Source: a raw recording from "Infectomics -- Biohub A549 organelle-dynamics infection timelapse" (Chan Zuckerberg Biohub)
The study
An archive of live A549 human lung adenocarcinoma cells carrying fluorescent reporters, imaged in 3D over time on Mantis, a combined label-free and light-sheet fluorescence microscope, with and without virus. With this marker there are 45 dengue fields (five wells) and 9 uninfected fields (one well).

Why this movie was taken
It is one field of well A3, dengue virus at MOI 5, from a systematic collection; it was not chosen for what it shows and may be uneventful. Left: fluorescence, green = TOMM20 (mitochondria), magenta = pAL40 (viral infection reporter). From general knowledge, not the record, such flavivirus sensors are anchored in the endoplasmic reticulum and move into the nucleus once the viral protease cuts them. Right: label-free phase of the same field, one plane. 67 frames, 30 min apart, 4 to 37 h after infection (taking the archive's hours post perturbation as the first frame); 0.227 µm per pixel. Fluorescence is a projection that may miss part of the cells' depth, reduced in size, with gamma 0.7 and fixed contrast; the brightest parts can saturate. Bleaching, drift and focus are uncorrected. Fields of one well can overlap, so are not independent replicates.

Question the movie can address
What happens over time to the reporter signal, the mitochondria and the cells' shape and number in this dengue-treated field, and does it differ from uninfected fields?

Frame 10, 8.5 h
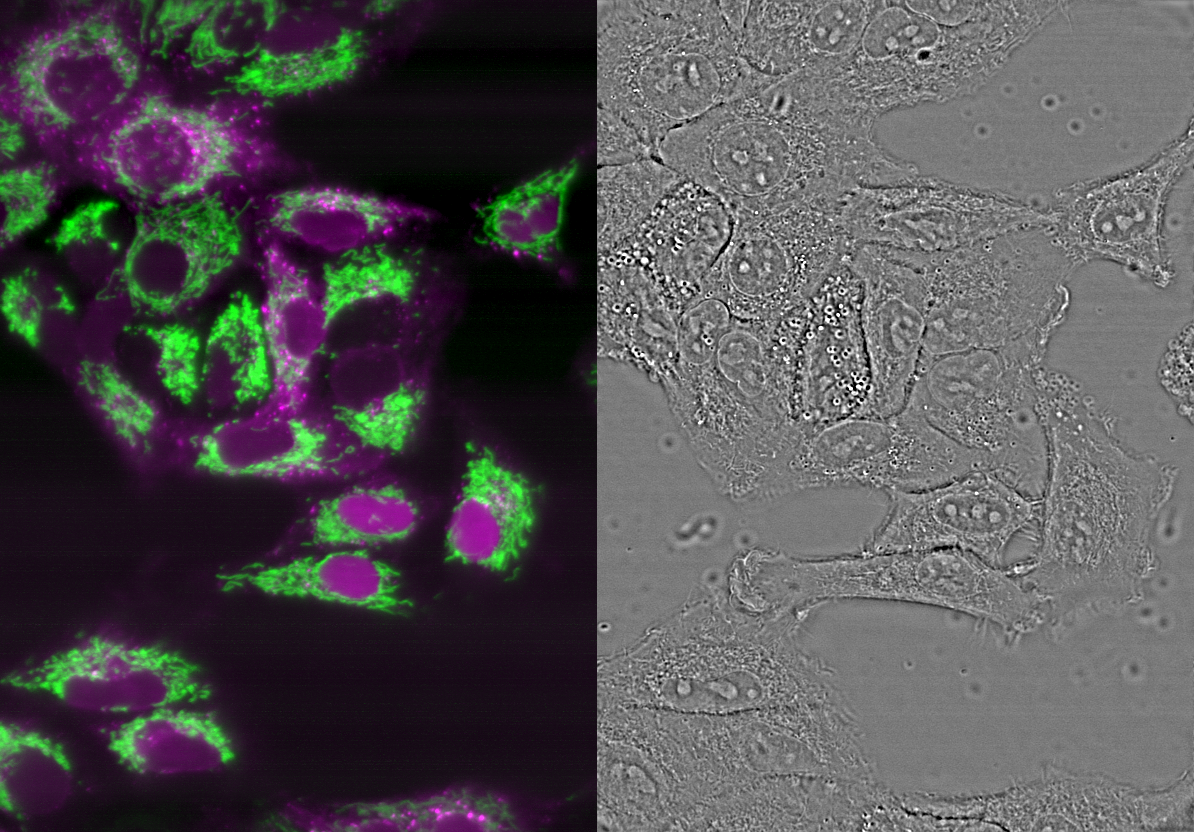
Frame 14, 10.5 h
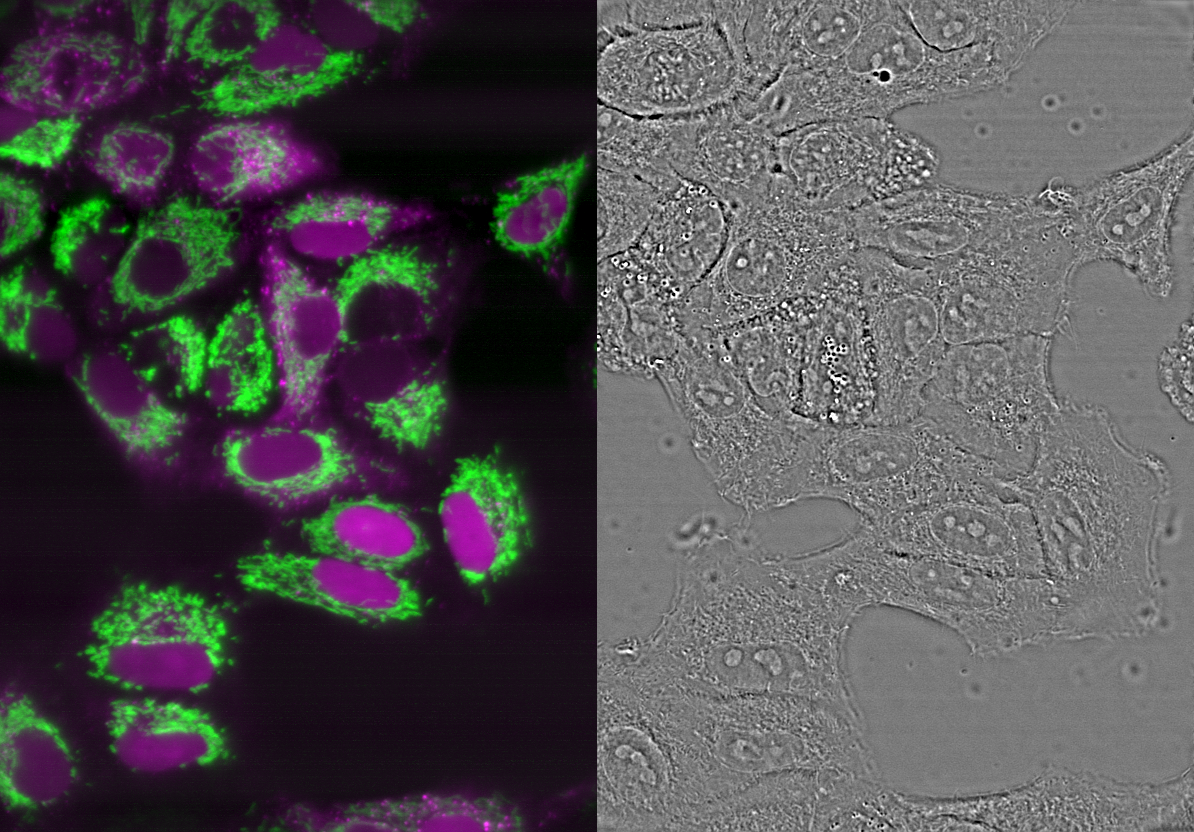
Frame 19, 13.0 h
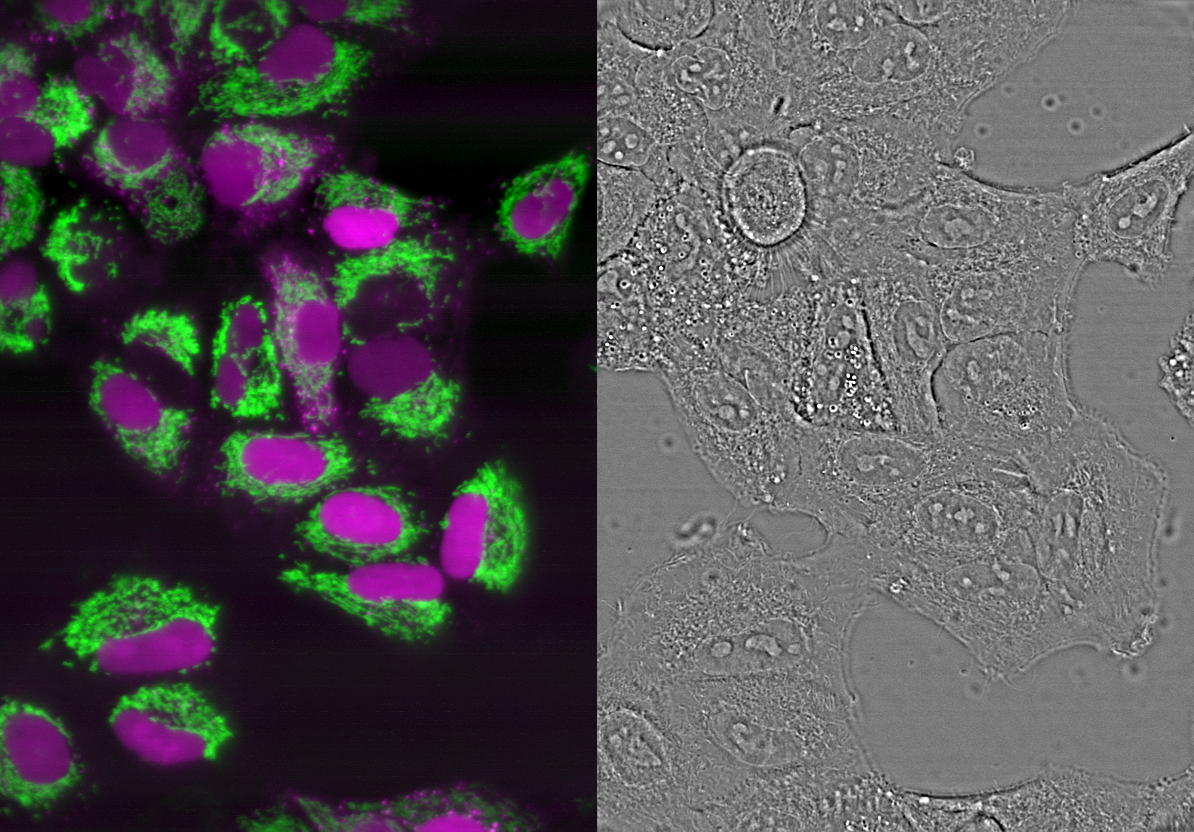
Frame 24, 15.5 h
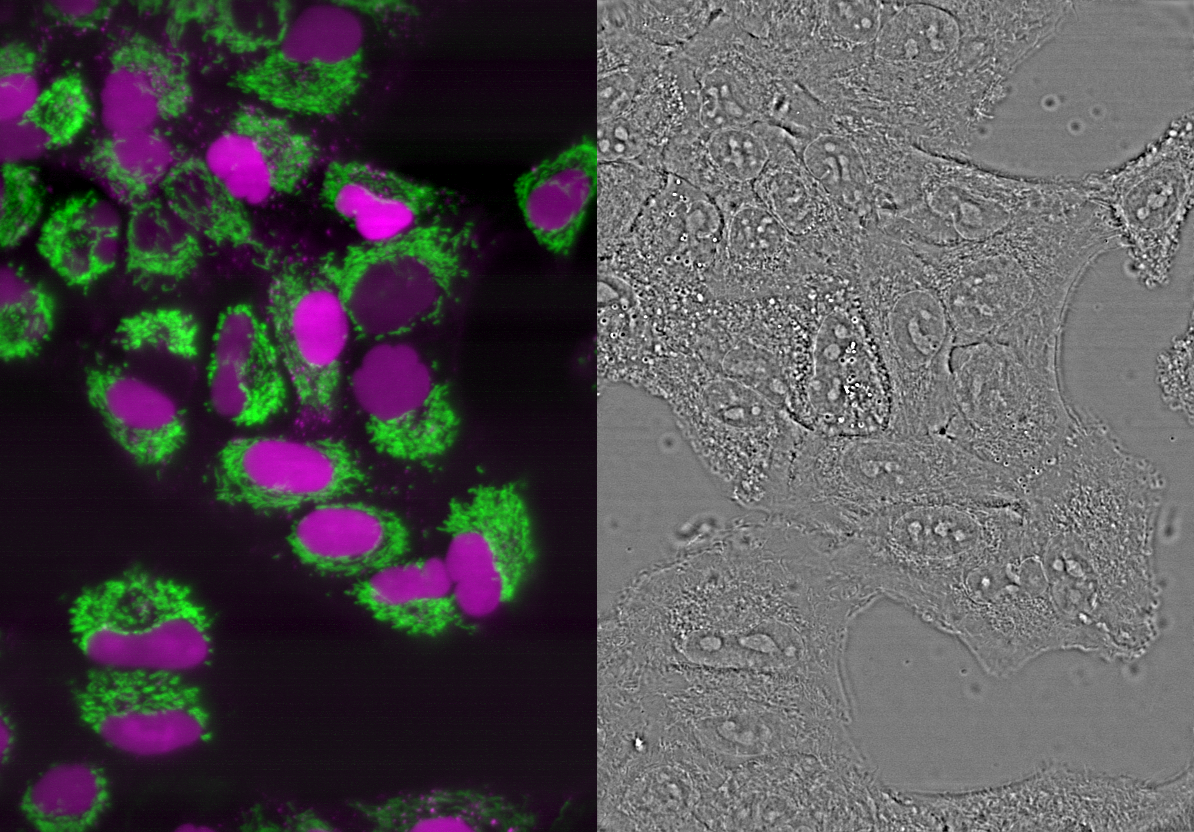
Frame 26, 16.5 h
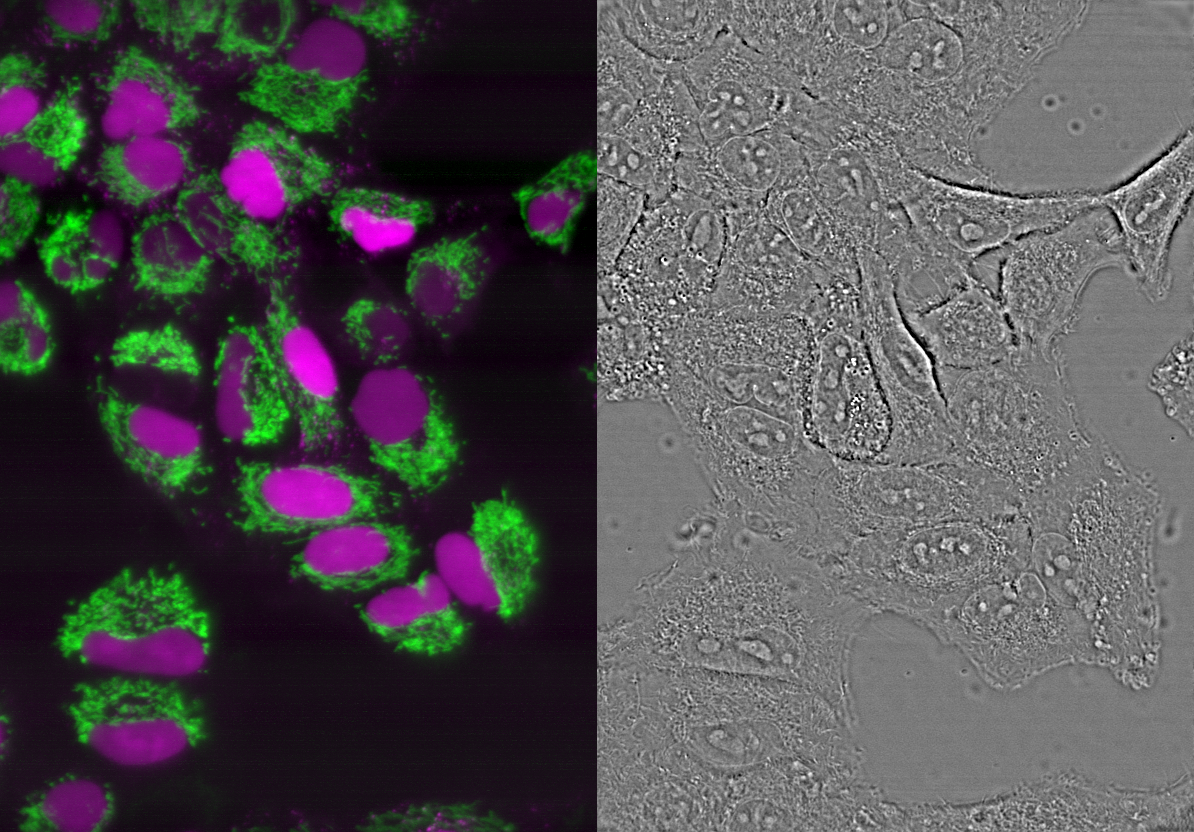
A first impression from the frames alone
Cells rich in cytoplasmic sensor switch late, while sparse lower and edge cells switch first. Seen: the lower and open-edge cells have filled nuclei by about 8.5-10.5 h. The cells with the most cytoplasmic reporter and puncta at 4 h, in the centre and upper left, keep it cytoplasmic until about 12-18 h. Inference: two explanations make different predictions. A large substrate load could take longer to cleave visibly, or cells at the island border could be infected earlier because they are more exposed. Either would make apparent infection time partly a property of the sensor or of position. The nearly dark, low-reporter cells that stay unfilled are exceptions.

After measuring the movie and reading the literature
Cells near gaps tend to switch sensor earlier
Among 93 dengue-treated cells in five wells, the infection sensor tended to enter the nucleus about two hours earlier in cells near open space and in cells carrying little sensor, but the scatter is wide, nearness to a gap could not be separated from low crowding, and the cause was not tested.

This reporter sits in the cytoplasm until the viral protease frees it to enter the nucleus (general knowledge in the record). The first reader saw lower, edge cells switch early and reporter-rich cells late, and suggested substrate load or exposure.

The decisive tests are missing. There is no viral RNA or NS3 stain, no control of cell size or cell cycle, and no experimental change in sensor level. What follows is association.

In the main field 7 of 7 lower or edge cells crossed a nuclear/cytoplasmic ratio of 1.5 by 11.5 h, and 8 of the other 9 later. However, 15 of the 16 onsets were set by eye and the groups chosen after viewing. The contrast with richness is misleading: five dim interior cells were as late as four rich ones, and load does not predict onset here (r=0.16). Nor, on its own, does measured edge distance (r=0.32, p=0.22).

Across 93 cells in five dengue wells, later onset goes with more reporter (r=0.36), greater distance from a gap (0.39) and more neighbours (0.36), with the same sign in 5 of 5 wells, though few wells are significant alone. Extreme thirds differ by about two hours and roughly 70% of rank variance is unexplained. With density in the model, edge distance is not significant (t=1.5), so exposure and crowding cannot be separated. In one uninfected field at most 6% of nuclei cross the threshold.

If abundant sensor saturated the protease, rich cells should fill more slowly. In 55 automatically measured traces, almost all from the other four wells, rise duration is unrelated to load (r=-0.07) and the rise is steeper. The first 10% of the rise follows edge distance better than load (t=2.8 against 1.7), but half-rise time follows load and not edge (3.0 against 0.5), and a fixed absolute rise is borderline for both. I favour earlier protease onset in exposed, sparse cells, at about 50%, with a load association of unknown cause.

Could the processing produce it? Projection and gamma cannot create nuclear filling that the control lacks. They could bias timing: load is projected brightness, neighbours enter the ring, and background varies by row. The density effect fades in the nucleus-only measure (0.11). Load and edge persist there and without background subtraction. A TOMM20 thickness proxy does not remove the load effect.

No paper accompanies the record. Influence of edge position and cell size on dengue infection is already reported from fixed screens (PMC3259109), and roughly 8 h onset with a similar sensor from live imaging (PMC9640912). In the passages read I found no test of sensor level against onset. The practical message is to account for position and expression when reading onset times.

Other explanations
(1) Large substrate load takes longer to cleave because the protease is saturated (about 15% as main cause). For: load r=0.36 in 93 cells and t=3.1 in the joint model; half-rise time follows load (r=0.46; t=3.0 with edge). Against: simple saturation predicts a longer rise, but in 55 traces 10-90% duration does not depend on load (r=-0.07, p=0.60; medians 12 frames low, 11 high) and the rise is steeper in rich cells (r=0.37). Load fails in the main field (r=0.16). A null result in 55 cells does not exclude a small effect.
(2) Load marks a cell state, or the sensor acts as a decoy that delays infection (about 15%). For: a load association without slower filling. Against: load is only borderline for the start of the rise with edge in the model (t=1.7) and for a fixed absolute rise (r=0.28, p=0.051). Needs sensor level to be varied experimentally; not testable here.
(3) Measurement bias (about 15%): neighbours' cytoplasm in the ring, projection haze, row background of up to 0.055 against cells of 0.1-0.4, unblinded onsets. For: density falls to r=0.11 in the nucleus-only measure; 38 of 93 onsets set by eye. Against: load and edge remain in the nucleus-only 10%-rise measure (0.37, 0.46) and without background subtraction (0.49, 0.47).
(4) Random onset only (about 5%): within-field permutation tests argue against it, though about 70% of rank variance is unexplained.

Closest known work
PMC3259109 (Knapp 2011; passages read) is nearest: dengue and hepatitis C RNAi screens in which single-cell infection depends on cell size (33% of the dengue context variance), cell number (28%), edge/centre position (20%) and density (7%). It also states that Snijder et al. found edge/centre location the main factor for dengue. Same: population context, including edge position, influences dengue infection. Different: fixed endpoint, no onset times, no sensor load; direction of the edge effect not given in the passages I read. Snijder et al. itself was not found or opened.
PMC9640912 (FlavER 2022; passages read): ER-anchored dengue protease reporter; nuclear signal from about 8 h after infection, 50% time measured in 23 cells, none in mock. Its authors say the reporter does not attenuate the virus. Same: sensor type and timing. Different: in the passages read, no test of reporter level or position against onset.
PMC4697809 (2015; passages read): live A549 dengue reporter virus, heterogeneous single-cell timing; no edge or substrate-load analysis in the passages read.
Left as new: onset time, rather than endpoint, related to position and sensor level in the same cells, as correlations only.

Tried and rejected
Counting bright magenta objects as filled nuclei: rejected, it counts bright cytoplasm and gives equal numbers in uninfected cells. Replaced by a nucleus-based ratio.
Backward tracking from late nuclei: used only to recover daughters of dividing cells; forward tracking from 4 h otherwise.
'Lower' as a general predictor: rejected, height r=0.06.
Thickness (TOMM20 proxy): does not account for load (load t=3.0, TOMM20 t=-0.1). TOMM20 alone does correlate weakly with onset (r=0.21, p=0.045).
Slower cleavage in rich cells: not supported (r=-0.07).
Display saturation: under 0.7% of magenta pixels in sampled frames.
Not done: cell outlines and size, cell-cycle control, blind onsets, the other three uninfected fields, viral staining, varied sensor level.

